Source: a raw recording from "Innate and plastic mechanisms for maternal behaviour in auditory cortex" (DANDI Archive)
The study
Isolated mouse pups emit ultrasonic distress calls, and virgin females can learn to retrieve them while co-housed with a mother and litter. The authors imaged excitatory or inhibitory neurons in the auditory cortex of female mice during pure tones, recorded pup calls and calls with altered tempo, to ask how much call sensitivity is innate and how experience and oxytocin shape it.

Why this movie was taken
It is one of many recordings made to compare responses across sounds and animals; it was not chosen for what it shows. Mouse EV17 (C57BL/6) is a pup-experienced, co-housed virgin female. The single grey panel is in vivo two-photon imaging of the left auditory cortex, with a calcium indicator (type not recorded) in excitatory neurons; a cell brightens as calcium rises with firing. Pup calls with changed inter-syllable intervals were played, but sound times are not stored, so brightness changes cannot be tied to a sound. The clip covers 59.14 s (232 frames, about 0.26 s apart) from raw frames 558-791 of 1220. It has a 3-frame (0.8 s) running mean, slight smoothing, fixed contrast with gamma 0.7 and 1.5-fold enlargement. Motion and bleaching are uncorrected; scale is not recorded; the picture may be rotated or mirrored.

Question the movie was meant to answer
Which excitatory neurons change in calcium while tempo-morphed pup calls are played, when, and by how much?

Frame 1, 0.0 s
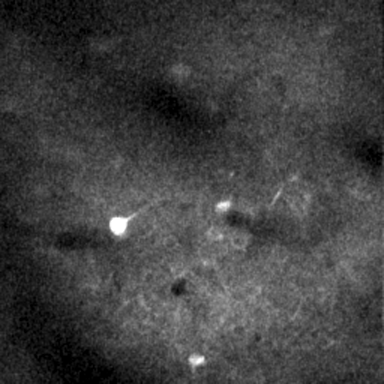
Excitatory neurons of the auditory cortex sit here in a mesh of dendrites and axons, most of them quiet. In such cells, synaptic input driven by sound triggers spikes, voltage-gated channels let calcium in, and the indicator brightens within a fraction of a second, then fades over about a second as calcium is pumped out. Cortical excitatory cells usually fire sparsely, so only a few may respond to any one call. The experiment asks which of this pup-experienced female's cells respond when the rhythm of pup calls is altered, since experience may widen the range of tempos they accept.

Near the centre, a few faint rings mark resting somata, with indicator in the cytoplasm and little in the nucleus. The diffuse glow is neuropil, and the dark patches are probably blood vessels or their shadows. One round soma is saturated and fills a process leading away from it; two smaller bodies are also bright. A single frame cannot separate firing from high resting calcium or heavy indicator expression. The evenly filled soma, with no dark nucleus, makes overexpression or poor health plausible, and clipping would hide further rises there. Transient rises and decays in the dimmer cells will be the better evidence of activity.

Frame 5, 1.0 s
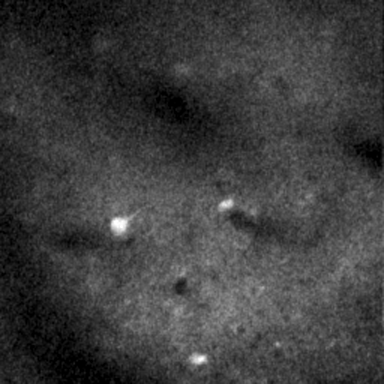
The cortex may be coming down from a shared bout of activity as the clip opens, while a small tissue displacement blurs the picture. Over one second the neuropil glow falls by about 6% and the very bright soma loses roughly a quarter of its contrast and is barely clipped. The thin neurite to the upper right of the central bright body and a patch below that body fade with them. Neuropil reports calcium in many dendrites and axons at once, so a fall across the field, together with a dimming soma and neurite, is what the end of a population burst would give.

Movement also contributes here. The tissue slides by about a tenth of a soma's width, and the resting texture matches its usual pattern less well than it does through most of the clip, so a slight change of depth is likely too. The central vessel's changed outline fits that, as does a small new bright spot near the lower bright body, since thin processes are the first structures to enter or leave a plane. Nothing within this second separates the two causes for any single neuron.

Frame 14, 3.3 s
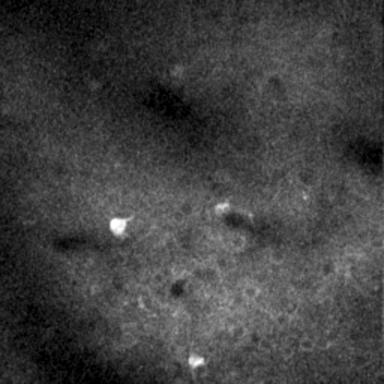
Two things happen together: the cortex slides back toward its usual position, and activity across the field seems to rise. Between 1.5 and 3.3 s the tissue returns by about a fifth of a soma's width and the resting pattern sharpens, so many dim rings with dark nuclei become clearer below the central vessel and around the small dark vessel. Refocusing explains that sharpening, and the loss of the small spot near the lower bright body.

The neuropil also gains about 6% and the very bright soma brightens, with the increase spread over nearly the whole labelled field. A plane shift would be expected to dim some structures as it brightened others, so a modest rise in calcium across many processes is a reasonable reading, though not a secure one while the tissue is moving.

Two cells near the edges rise and fade over one to two seconds: a ring far to the upper right at about 1.5-2.0 s, and a soma at the left margin that brightens by 1.5 s and dims from about 2.5 s. Both have the length of a brief calcium transient, but both coincide with the displacement.

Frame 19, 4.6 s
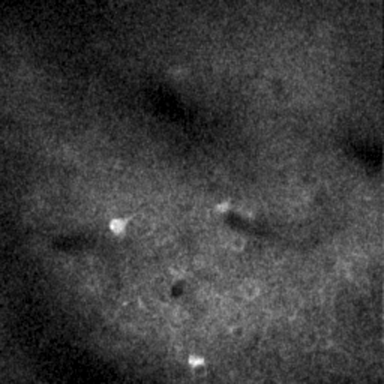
Activity across the local circuit probably subsides, because the neuropil and the very bright neuron fade together while the tissue is nearly still. From 3.3 to 4.6 s the neuropil loses about 7%. The bright soma peaks near 3.9 s, then loses about a third of its contrast. Calcium being cleared after a brief shared bout of spiking would give this, with the neuropil reporting the dendrites and axons that took part.

Movement explains less here than in the first two seconds. The sideways shift is only about a twentieth of a soma's width, and the resting pattern matches its usual appearance as well at the end as at the start. The fine rings near the small dark vessel probably lose contrast partly because their surroundings dim, while the soma below the central vessel and the one to the right of the small vessel keep clear rims around dark nuclei. The paired bright specks to the right of the central vessel vanish, which could be fading calcium or thin processes slipping out of focus.

The bright soma's decline is therefore better read as falling calcium than as depth.

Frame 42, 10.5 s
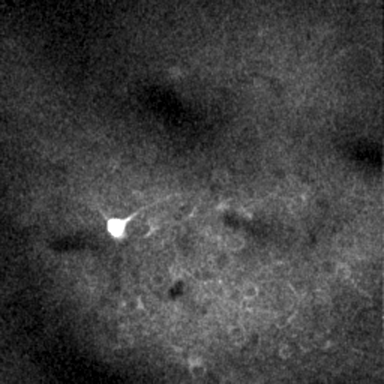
The very bright neuron fires at least two strong bouts. Its soma contrast doubles by 6.7 s, rising in well under a second, and falls halfway back within about a second. It stays low until 10.0 s, then rises again to clipping by 10.5 s, as a long process and a shorter one on the opposite side light up. Spikes spreading back into the dendrites would open calcium channels there and give this pattern. The tissue hardly shifts sideways during this second rise, so movement is a weak explanation.

Around 9.2 s a separate set of processes to the right of the central vessel brightens together for about a second: a short stretch beside the field's resting rings, a long bright segment farther out and a fork nearer the vessel. The rings and the vessel around them keep their outlines, so this looks like calcium in the dendrites or axon of one cell, or of a few that fire together, whose soma is not in view.

The lower bright body loses more than half its contrast between 5 and 10 s while the neighbouring ring persists. This decline is slow for one transient, and calcium cannot be told from gradual defocus there.

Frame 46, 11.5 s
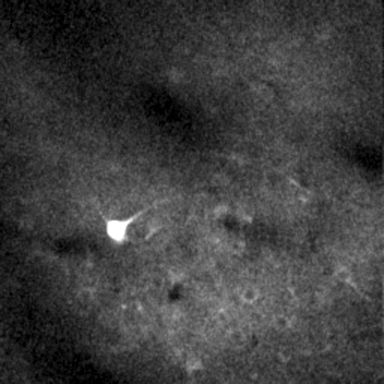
The very bright neuron keeps firing, or is still loaded with calcium, and its dendrites and neighbours are active with it. Its long process brightens to about 11.0 s and the opposite process lights up too, while the soma stays clipped. The small branched structure beside it and a forked process toward the central vessel peak at the same time. The neuropil has risen by about 8% since 10.0 s and is brightest around 11.0 s. Brightening of soma, dendrites, neighbouring processes and neuropil together is what a shared bout of excitation would produce, strengthening the burst suggested at 10.5 s.

The fade that follows is mixed. By 11.5 s the long process has lost about a third of its signal from its far end. Thin dendrites generally clear calcium faster than somata, so the dendrite may empty while the soma stays bright. From about 11.0 s, however, the tissue also slides by about a tenth of a soma's width, some fine processes are lost, and a new thin one appears beyond the central vessel, so refocusing contributes to these late changes.

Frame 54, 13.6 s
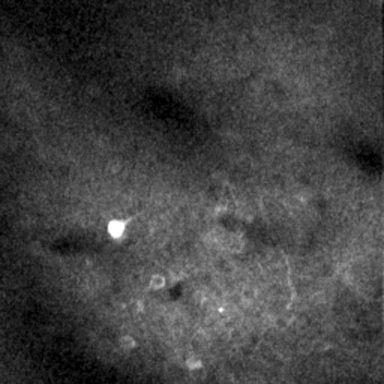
Several neurons and processes begin to fire within about half a second. The soma left of the small vessel is dark at 12.8 s and a bright ring of cytoplasm around a dark nucleus by 13.3 s, still bright at 13.6 s. A compact spot below and right of the vessel, probably a dendrite or bouton seen end-on, and a long thin neurite farther right appear with it. A soma up and left of the lower bright body starts to brighten by 13.3-13.6 s. The neuropil gains about a tenth over the same interval, so many dendrites and axons are probably taking part.

Movement accompanies this but does not explain it well. The tissue begins to slide after 13.1 s, and the central vessel becomes less distinct. Yet many structures brighten while very few dim, whereas a new plane should exchange one set of cells for another. The ring beside the small vessel remains less certain until its decay is seen.

From 11.5 to 12.8 s the very bright neuron's processes fade while its soma stays clipped, as expected if dendrites clear calcium first, although the tissue is also shifting back.

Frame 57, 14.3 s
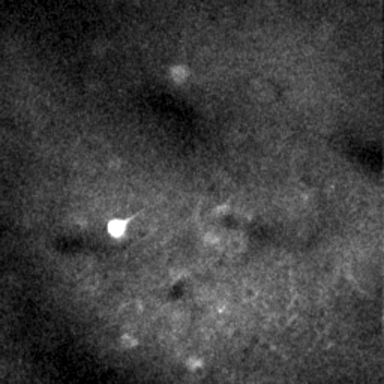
The burst of activity spreads to new cells, and the soma beside the large dark vessel now fires. It is flat until 13.6 s, then climbs steeply and nearly doubles its brightness by 14.3 s. Spikes opening voltage-gated channels would raise calcium on this timescale. Its evenly filled look could mean indicator in the nucleus, or a plane that grazes the cell.

The active cells peak one after another. The spot below the small vessel and the soma left of that vessel are brightest near 13.6-13.8 s, a patch beside the ring below the central vessel at 13.8 s, and the soma up and left of the lower bright body at 14.1 s, with the vessel-side neuron still climbing. Such a stagger fits cells recruited in turn better than a single plane change, which should alter them together.

The tissue slides by about a seventh of a soma's width meanwhile. The ring left of the small vessel is lost by 14.3 s, faster than its neighbours fade, so that cell may owe part of its disappearance to the movement. The very bright neuron's process lengthens again and its soma stays clipped, consistent with renewed firing.

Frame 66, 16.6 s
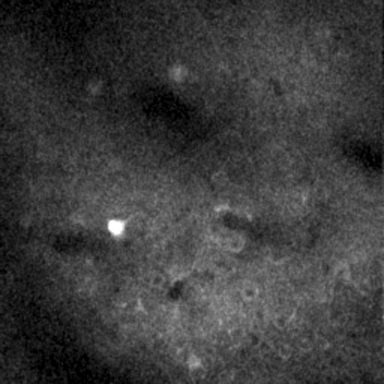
Calcium is being cleared after the burst, and the neuron beside the large vessel gives a well-formed transient. It peaks at 14.6 s at a little over twice its resting brightness, showing thin processes by 14.8-15.1 s, then fades to half of its rise in about 1.8 s. Its rise took about half a second. That fast rise and slower fall is the signature of a short train of spikes followed by calcium extrusion and indicator unbinding. A cell drifting through the plane would have no reason to leave more slowly than it entered.

The tissue is steady here, with the resting rings and vessels in their usual pattern from 15 s onward, so defocus is a poor explanation for the fade. The soma up and left of the lower bright body, active at 14.1 s, also falls to half within a second. The very bright soma declines slowly and clips less, as if firing stops and its large calcium load drains.

Some rings still come and go: two near the very bright neuron appear by 14.8 s and are largely lost by 15.9 s. The soma below the central vessel shows a broader outline by 16.4 s as the bright patch beside it fades, so it is weak evidence for a change of depth.

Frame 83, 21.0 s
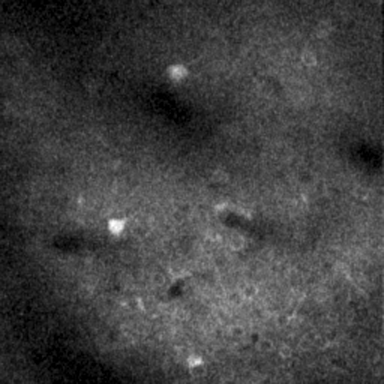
The neuron beside the large vessel fires again, more strongly than at 14.6 s. It stays dim to 18.2 s, brightens within about half a second, and peaks at 19.5 s at more than twice its pre-event brightness. A thin process above it lights up as well, probably a dendrite invaded by spikes. By 21.0 s it has lost almost half of its rise, so this decay resembles the first one.

A brief movement coincides with the rise. Around 19.2-19.5 s the ring right of the small vessel and the resting rings at the lower right blur, and the tissue slides slightly. The pattern then recovers by about 20 s, yet the neuron remains far brighter than it was at 18 s in the same view. The persistence is therefore calcium rather than focus. Somata also change relatively little with shifts of a few micrometres, unlike boutons (PMC7318612). The movement and the firing may share a cause, such as a startle or a change of arousal, but the animal is not in view.

The very bright soma comes out of clipping by 20.5 s as its calcium continues to drain. A ring far to the upper right emerges at 21.0 s, too late to judge.

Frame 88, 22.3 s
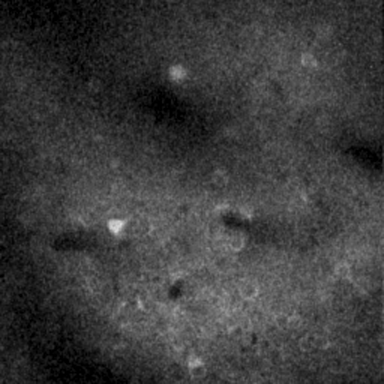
A small group of neurons fires together. The soma far to the upper right climbs from nothing to about twice its resting brightness by 21.8 s and is close to half its peak again by 22.3 s, a clear calcium transient. A small soma above the very bright neuron and a fainter one near the right end of the large vessel rise and fall over the same second. The neuropil is brightest just before them, at about 21.2 s, which suggests that the cells were recruited by shared synaptic input.

The tissue is nearly still up to 22 s and the resting pattern is well preserved, so cells crossing the plane are an unlikely explanation. The upper-right soma's change from a ring to a more angular, filled body fits cytoplasm becoming bright enough to blur over its nucleus. The loss of the branched process over the small vessel and of the oblique neurite at the right may be calcium leaving thin processes, although small shifts in focus affect these most.

The neuron beside the large vessel keeps dimming and loses its process, continuing the decay that began at 19.5 s. The very bright soma also fades.

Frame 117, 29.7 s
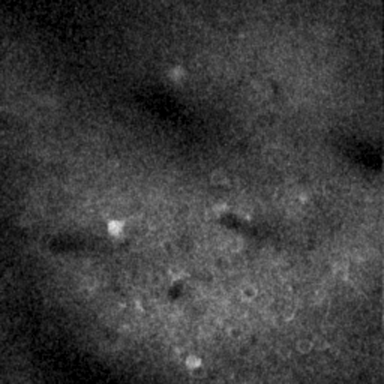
At least three neurons fire in turn through these seven seconds. The upper-right soma, active at 21.8 s, rises again more slowly from 23.6 s to a peak near 25.9 s, with a weak rise in the small soma above the very bright neuron, its partner at 21.8 s. The very bright neuron then fires: its soma jumps by almost half in under a second, reaches clipping at 26.6 s, and is halfway back down in about 1.2 s. About half a second after its peak, a neuron far to the left of the large vessel reaches its own. It is barely detectable at 26.1 s, nearly twice as bright at 27.1 s with a thin process showing, faint by 28.4 s and almost gone by 29.7 s.

The tissue slides by about a sixth of a soma's width between 26 and 27 s, but the resting pattern stays intact, so movement does not account for these rises. The fast onset and slower fall of both cells fit bursts followed by clearance. Their offset could mean loosely shared input, though one coincidence cannot show it.

The neuron beside the large vessel adds a small rise near 27.6 s and ends dimmer as that calcium clears. The ring right of the small vessel stays dim around its dark nucleus, a neuron that shows no clear response.

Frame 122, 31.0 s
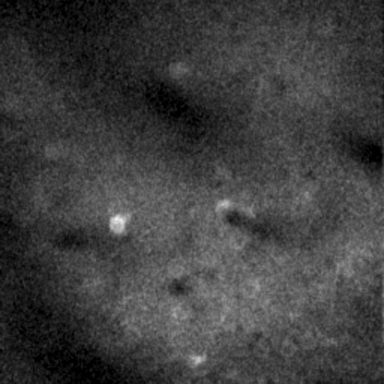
The brain shifts sideways and probably in depth, one of the clearest movements so far, so these excitatory neurons are being cut at a new level and no firing event separates cleanly from it. From 29.7 to 31.0 s the tissue slides by roughly a quarter of a soma's width, and the resting pattern loses definition. The ring right of the small vessel fades by 30.0-30.2 s and is gone by 30.5 s, along with the small bright processes left of that vessel. A faint soma emerges below the vessel from 30.5 s, while the lower bright body shrinks to an irregular patch. Falling calcium could dim some of these cells but would not displace the vessels with them.

The body at the end of the central vessel brightens from 30.5 s into a crescent hugging the vessel. Calcium could be rising there, but its changing outline also suits refocusing. A soma to the left of the large vessel appears at 30.2 s, is clearest near 30.5 s, then broadens and fades by 31.0 s. It lies well away from the neuron that fired at 27.1 s, so it is a different cell and does not bear on that transient. The very bright soma becomes rounder and stays below clipping.

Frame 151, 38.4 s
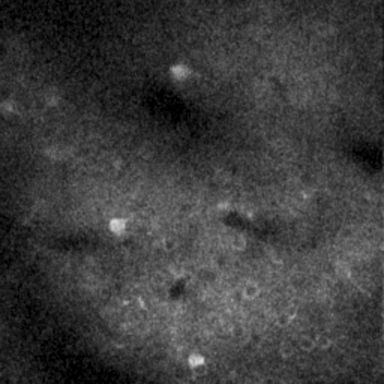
Once the tissue settles, two neurons near the large vessel fire in close succession. The far-left neuron that fired at 27.1 s doubles its brightness by 36.4 s, rising in about half a second and falling halfway in 1.3 s. The neuron beside the large vessel begins to rise with it, then steps higher to a peak at 37.1 s, more than two and a half times its earlier brightness, and is halfway back after about 1.7 s. The very bright neuron rises modestly near 36.5 s. Recurrence of the same fast-rise, slow-fall shape in cells that have shown it before favours spiking. The vessel-side soma stays evenly filled even at modest brightness, with no dark nucleus resolved.

Movement dominates the first part of the interval. The tissue sits displaced by about a fifth of a soma's width through 33-35 s, and the lower bright body and the body at the end of the central vessel are brighter during that time. A soma near the dark vessel left of the very bright neuron peaks at 32.0 s and another at the left margin at 32.8 s, also while the tissue is displaced, so these four remain ambiguous. By 36 s the resting pattern has recovered and the lower body starts to dim as the vessel-side neuron brightens. The left-margin soma gives a brief second rise at 38.4 s.

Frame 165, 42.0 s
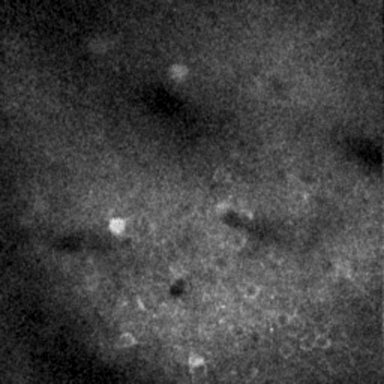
A set of processes and then a soma fire in turn. Around 40.2-40.5 s the processes to the right of the central vessel light up together for about a second: the same short stretch, outer segment and fork that brightened at 9.2 s. The rings and vessel around them keep their outlines, so this is probably the dendrites or axon of one neuron, or a coactive few, being invaded by spikes again.

By 42.0 s a neuron up and left of the lower bright body shows a bright, angular ring of cytoplasm around a dark nucleus. It is probably the cell that was active at 14.1 s, now firing for a second time. Tiny bright spots nearby, likely boutons or dendrites in cross-section, appear with it, a faint soma left of the large vessel starts to brighten, and the neuropil gains about 7%. The resting pattern matches its usual appearance closely at this moment, so many active processes explain the new detail better than refocusing does.

The neuron beside the large vessel keeps dimming. It lost half its rise within two seconds of 37.1 s, and the longer tail suggests some continued firing. The lower bright body dims to about 41.2 s, then partly recovers as the neuropil rises.

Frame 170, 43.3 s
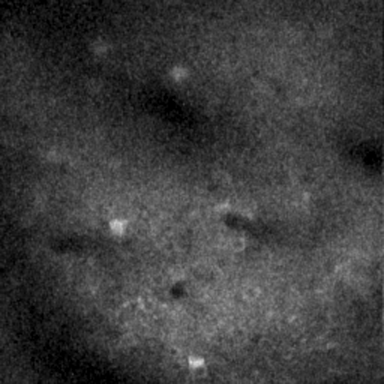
Calcium is being cleared from the cells that fired at 42 s. The neuron up and left of the lower bright body peaks near 42.5 s at almost twice its resting brightness, drops below half of its rise by 43.0 s and is nearly gone by 43.3 s. Its fall takes about twice as long as its rise and repeats the behaviour of the same site at 14.1 s, so a short burst is the likely cause. A soma left of the large vessel peaks slightly later, at 42.8 s, after roughly doubling its brightness, and is only beginning to fade.

The neuropil drops by about 7% over the same second. The tiny bright spots and the contrast of the rings at the lower right fade with it, as expected when dendrites and axons fall silent after a shared bout of input. A small shift of the tissue, about a twentieth of a soma's width, may blur the ring right of the small vessel, but it is too slight to remove whole somata.

The soma below the central vessel keeps its compact ring around a dark nucleus and shows no clear rise of its own. The very bright soma dims modestly, probably through falling calcium.

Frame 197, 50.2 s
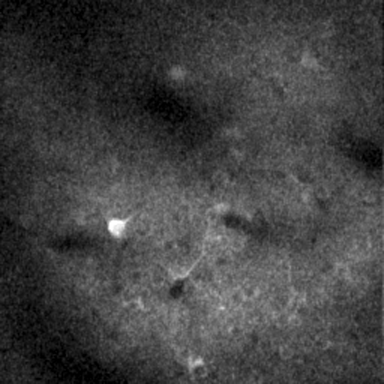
The local network has one modest shared bout, then begins a larger one. Around 45.1 s the neuropil gains about 6%, and the very bright soma, the lower bright body, the body at the tip of the central vessel and a short neurite to its right brighten together, then fade by 46.6 s. The resting pattern is intact throughout, so this is probably shared excitation rather than a change of depth.

From about 48 s the very bright soma climbs again, slowly, and reaches clipping by 50.2 s as its process shows. A bright spot right of the small vessel, perhaps a dendrite or bouton end-on, peaks at 49.2 s. By 50.2 s a long, thin neurite lights up from the small vessel toward the central one, and the soma far to the upper right, which fired at 21.8 and 25.9 s, starts to brighten. The neuropil is rising steeply at the same moment.

The tissue barely shifts as these appear, so the simplest reading is that neurons and processes are being recruited over about a second. The ring below the central vessel loses contrast against brighter surroundings. The lower bright body, dimming since 46.6 s, stays ambiguous, because its slow changes tend to follow tissue position.

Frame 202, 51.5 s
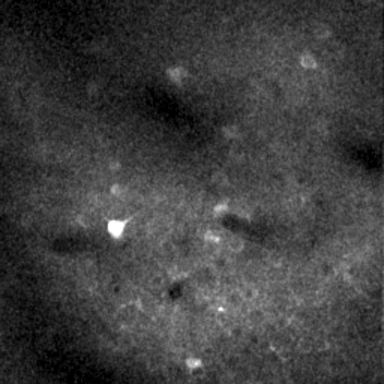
The strongest population event so far sweeps the field. By 50.7 s the neuropil is about 14% above its typical level, and many somata and processes have brightened within half a second of one another. The soma far to the upper right more than doubles its brightness by 50.7 s, the small soma above the very bright neuron does so by 50.9 s, and the two-lobed body below the central vessel's tip gains two-thirds by 50.9 s. The long neurite from the small vessel, a soma by the right end of the large vessel and the body at the central vessel's tip join them. About twenty sites are brighter than a second earlier and very few are dimmer. A plane shift would trade cells, so shared excitation is the best explanation. Unlabelled areas brighten much less than the neuropil, so this is not a change in illumination.

The upper-right soma and the small soma above the very bright neuron also rose together at 21.8 s. Their repeated pairing suggests common input or membership of one ensemble. Most of the newly active cells are already fading by 51.5 s, the small soma fastest. The very bright soma peaks at about 51.2 s while clipped, so its true rise is larger than it looks.

A tone, a call or an internally generated event could each trigger such a volley, and the sound times that would tell are missing.

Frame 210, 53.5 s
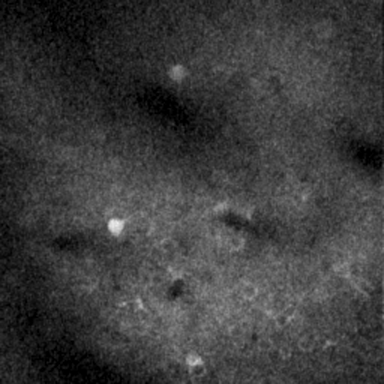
The circuit falls quiet after the volley, and each cell clears its calcium at its own pace while the tissue is steady. The small soma above the very bright neuron has faded first, followed by the two-lobed body, the neurite from the small vessel and then the soma far to the upper right, which still lingers at 52.2 s and is near baseline by 53.5 s. The resting pattern of rings and vessels is at its best match of the clip over this interval, so these losses are calcium clearance rather than the plane moving away. This confirms the two-lobed body as a neuron or process that fired.

With the glow gone, the forked process left of the small vessel and the resting rings at the lower right stand out again. The neuropil has returned to its resting level by 52.2 s.

The very bright soma falls more slowly and comes out of clipping by 53.3 s as its process fades. A larger calcium load or some continued spiking would prolong its decline. The neuron beside the large vessel, which took little part in the volley, gives a small rise near 52.7 s and then begins to dim.

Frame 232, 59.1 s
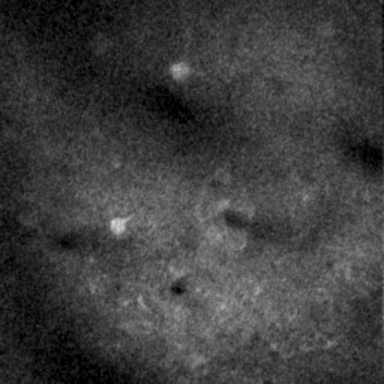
Firing continues in separate cells to the end of the clip. Around 55.0 s the processes to the right of the central vessel light up together for the third time, after 9.2 and 40.3 s, with the same shape and again for about a second. This is best read as one neuron's dendrites or axon, or a coactive few, firing repeatedly. The soma left of the large vessel that fired at 42.8 s nearly doubles again at 57.1 s. The two-lobed body beside the ring below the central vessel brightens briefly at about 58.1 s, as it did at 50.9 s.

The neuron beside the large vessel fades by 56.3-58.1 s, then climbs steeply to about 1.7 times its resting brightness by 59.1 s. Its earlier transients make another burst likely. The tissue also slides by about a seventh of a soma's width in this last second and the resting pattern degrades, so this event is less secure than those at 14.6, 19.5 and 37.1 s, and its decay falls outside the clip. The lower bright body fades slowly until nearly lost, through defocus or falling calcium.

Across the clip many neurons show fast-rising, slower-falling calcium transients that outlast or occur without tissue movement. Without sound times, none reveals tempo sensitivity.

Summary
Excitatory neurons of auditory cortex turn synaptic drive into spikes; calcium enters through voltage-gated channels, and the indicator brightens before calcium is pumped out. Here most cells stay dim, often as rings around dark nuclei, while a sparse minority fire. Many events rise in about half a second and fade to half in one to two seconds. The neuron beside the large vessel does this at 14.6, 19.5 and 37.1 s, with a smaller rise at 27.6 s and an unfinished one at 59.1 s. A neuron far left of that vessel fires at 27.1 and 36.4 s, one up and left of the lower bright body at 14.1 and 42.5 s, and the upper-right soma at 21.8, 25.9 and 50.7 s. The very bright neuron fires at 6.7 s, for several seconds from 10.2 s, at 26.6 s and around 51 s.

The neuropil swells repeatedly, usually by 2-8%, as dendrites and axons are driven together. The largest swell, about 14% at 50.7 s, recruits some twenty sites. Movement is real but smaller than these changes suggest, mostly under a quarter of a soma's width. It matters most at 0-2, 11, 13.5-14.3, 19.2, 30.5-31.5, 33-34.5 s and in the last second.

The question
The movie shows which neurons change, when, and roughly by how much, but not to which sound. Clear responders reach about 1.7 to 2.6 times their pre-event brightness, surroundings included. The clipped very bright soma gives only a lower bound, about 1.4 to 1.7 times. Depth shifts do not explain the best events: the resting pattern is the same before and after, many sites brighten while few dim, and these cells' brightness does not follow tissue position. The two other bright bodies and two somata near the left edge do follow position and remain ambiguous, and the ring left of the small vessel at 13.6 s is uncertain. Amplitudes are approximate, because frames are averaged over 0.8 s and neuropil contributes. Without sound times no change can be assigned to a call or tempo, and one animal cannot show an effect of experience.

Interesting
1. The upper-right soma and the small soma above the very bright neuron rise together at 21.8 and 50.7 s, with a weaker joint rise near 25 s, far more alike than chance timing would give. They may share input or belong to one ensemble. In another recording of this mouse in the same field both stay silent, which would fit different ensembles answering different trials, as reported for repeated sounds in auditory cortex (PMC12685297). Confidence in the pairing is moderate; sound-aligned repeats would test it.

2. The very bright soma has no dark nucleus even when it is well below clipping, so clipping alone does not hide one. Nuclear filling is linked to heavy expression and weakened, slowed responses (PMC9699699). Yet this cell responds strongly and often, so it is not simply unresponsive. High expression with intact firing is my guess, with low to moderate confidence. Depth stacks and histology would test it.

3. One set of processes right of the central vessel lights up in the same shape at 9.2, 40.3 and 55.0 s, for about a second each time, while rings and vessel beside it stay unchanged. It is probably the dendrites or axon of one neuron, or a few firing together, whose soma lies outside the plane. Confidence that this is activity is fairly high; its source is unknown. Volumetric imaging would trace it.

